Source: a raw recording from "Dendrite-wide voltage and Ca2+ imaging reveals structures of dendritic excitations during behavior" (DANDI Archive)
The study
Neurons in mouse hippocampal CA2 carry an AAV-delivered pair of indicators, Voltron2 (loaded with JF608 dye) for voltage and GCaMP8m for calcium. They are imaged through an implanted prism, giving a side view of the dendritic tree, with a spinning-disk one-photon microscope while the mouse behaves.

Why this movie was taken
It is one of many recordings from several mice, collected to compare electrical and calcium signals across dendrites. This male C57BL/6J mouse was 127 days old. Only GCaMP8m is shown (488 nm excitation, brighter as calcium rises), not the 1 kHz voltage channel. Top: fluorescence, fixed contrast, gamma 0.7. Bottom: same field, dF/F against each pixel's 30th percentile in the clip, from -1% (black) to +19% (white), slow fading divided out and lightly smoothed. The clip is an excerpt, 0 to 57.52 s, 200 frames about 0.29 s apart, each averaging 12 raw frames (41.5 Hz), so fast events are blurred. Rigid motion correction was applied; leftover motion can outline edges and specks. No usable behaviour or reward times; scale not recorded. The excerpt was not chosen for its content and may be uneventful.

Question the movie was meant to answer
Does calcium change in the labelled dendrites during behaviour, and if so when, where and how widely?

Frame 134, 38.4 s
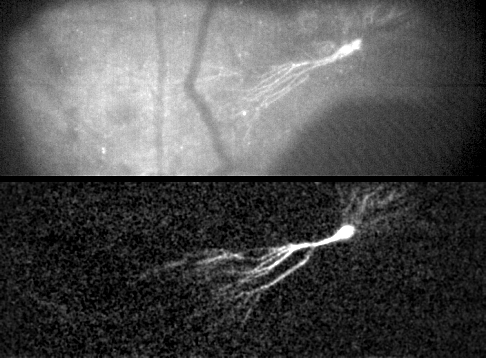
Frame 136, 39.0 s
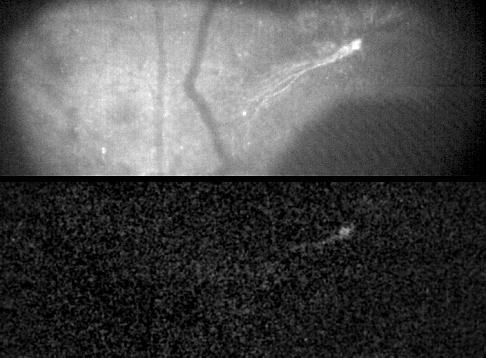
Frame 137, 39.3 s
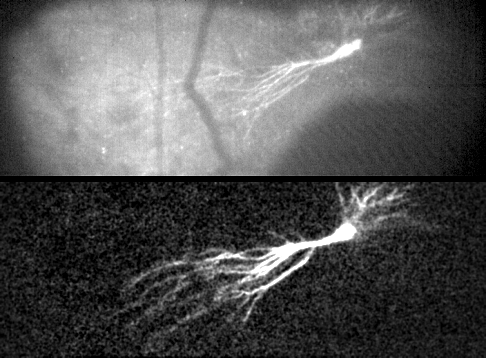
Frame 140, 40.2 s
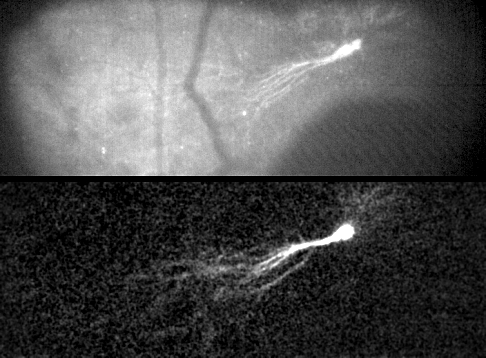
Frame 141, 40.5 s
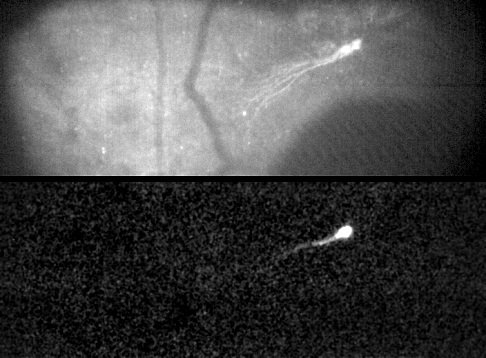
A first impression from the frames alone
A recurring dendritic spot, once apparently alone and once just before the probable third cell body. Frames: a small spot beside the bent vessel is active for one frame at 34.7 s without a clear soma, and again at 50.6 s, one frame before the branched process and the third cell body brighten. At 50.9 s the far stretch outshines the faint link toward the soma despite a brighter local background. Inference: the process may have a local hotspot where clustered input or a dendritic spike starts before somatic firing. Alternatively it belongs to another cell, or crosses focus at that point.

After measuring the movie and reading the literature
A dendritic spot lit before its branch
In one mouse hippocampus, a tiny point beside a blood vessel brightened with calcium twice in a minute, once with no visible activity in the rest of its branch and once about 0.3 seconds before the branch and a cell body lit up, which could be a local dendritic signal or another fibre crossing there.

The tests that would decide the mechanism, a z-stack tracing of the process and 1 kHz voltage at spot and soma, cannot be run on this clip. What follows concerns one site in one mouse, with 2 early or isolated episodes and 1 whole-cell event.

At 50.9 s (frame 177) a branched process and a third cell body brighten together. The question was whether one point on that process, right of the bent vessel, is active by itself. It is. Local dF/F at (207,60) rises by 3.4% at frame 121 and 3.0% at frame 176, against a noise sd of 0.8%. The two positions coincide within one pixel. Image shifts are under 0.1 px, and other positions along the same vessel edge are quiet at frame 121.

Each displayed frame averages 12 raw frames, so frame 176 might merely catch the start of the frame 177 event. Then all parts should be scaled alike. The spot stands at 0.55+-0.08 of its frame 177 value, the rest at 0.09+-0.04; at frame 121 the figures are 0.40 and 0.05. Among 19 patches of the process the spot departs most from common scaling in both frames, and none of 516 surrogate frames, built from 172 quiet frames, matches it. Against this, a noisier disk scan gave only z 2.6, similar isolated peaks exist elsewhere in the field, and the rest of the cell was perhaps slightly active at frame 176 (z 2.4). The first report's claim of a brighter far stretch fails.

Seen: a faint local signal. Untested: whose it is and what causes it. A spine cluster or branch point of the third cell is the simplest reading, but fibres cross here and imaging is one-photon; a bouton or other dendrite would look the same. Only 1 of 2 spot episodes was followed by the cell, so a trigger role is not shown.

In 1 of 5 other movies, rec_16245456, a bead leads its thin beaded line in one event, yet outlasts it and may be axonal.

The nearest work I opened, PMC13475495, already shows dendritic calcium with little somatic signal in CA3, often followed by more activity. Rare isolated spine and branch events (PMC6821494), interneuron hot spots that lead (PMC9640570) and CA2 dendritic spikes before somatic firing in slices (PMC4270080) are also known. What is left as new is at most a point-like site in CA2 in vivo. The source preprint was not readable.

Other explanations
1. Another structure crossing there (bouton, spine or dendrite of another or out-of-focus cell), about 33%. For: the f121 event stands alone; the f177 shape has extra lobes near (205,52) and (212,66); bead-like lines that may be axons occur in rec_16245456. Against: match in place and timing to the process; neither is decisive.
2. Noise plus selection by the first reader, about 9%. For: isolated peaks of similar z occur across the field; the spot was picked after looking. Against: two of the strongest peaks share a pixel; 0 of 516 surrogate frames match.
3. Frame 176 simply catches the start of the f177 event (frame averaging), about 6% as a full account. Each frame averages 12 raw frames, so averaging can move an onset between frames but would scale all parts alike; the spot is 0.55+-0.08 and the rest 0.09+-0.04, and the common-scaling surrogates fail. Region-specific rise times remain possible, but the neighbouring thin branches are at 0.17-0.19. It does not explain f121. Higher gain at a crossing or better focus does not change the ratio.
4. Brain motion, vessel edge or haemodynamics, about 4%. Shift and other edge positions are quiet, though slow dark patches appear near the vessels at f178-180.

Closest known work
NEAREST: PMC13475495 (opened, passages): CA3 pyramidal cells in navigating mice show fast, dendritically initiated Ca2+ spikes with small or undetectable somatic signal, often followed by more somatodendritic events over seconds. Same: dendritic calcium without clear soma, then cell activity. Differs: CA3, larger footprint matched to morphology, 64 events from nine cells. LEFT AS NEW here: at most a point-like site in CA2, active in 2 episodes, one of them one frame before the cell.
PMC6821494 (opened, passages): motor cortex; isolated single-spine and branch events occur but are rare. Same kind of isolated local signal; spines are resolved there.
PMC9640570 (opened, passages): PV interneurons in awake mice; dendritic calcium spikes start at hot spots about 5.4 um wide, the centre about 14 ms earlier, with location varying between events. Differs: interneuron, millisecond lead.
PMC4270080 (opened, passages): CA2 slices; dendritic Na+ spikes precede and drive somatic firing, with a large local spike at the main branch point in the model. Differs: slice electrophysiology with stimulated input.

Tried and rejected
Motion regression, vessel-edge controls, random-disk null (0.67% of disks reach the f121 value), saturation, common-onset scaling, cell 1/cell 2 bleed-through and patch look-elsewhere surrogates: none explains the spot. Rejected: far stretch brighter than the link. Recurrence counting at low threshold judged too weak, because 51 peaks make chance coincidences likely. A bead measurement in rec_16245456 at a wrong pixel was redone. The kinked branch at (102,118) there is not a clean analogue: f136 spot 0.37 vs branch 0.19, f47 0.38 vs 0.35.

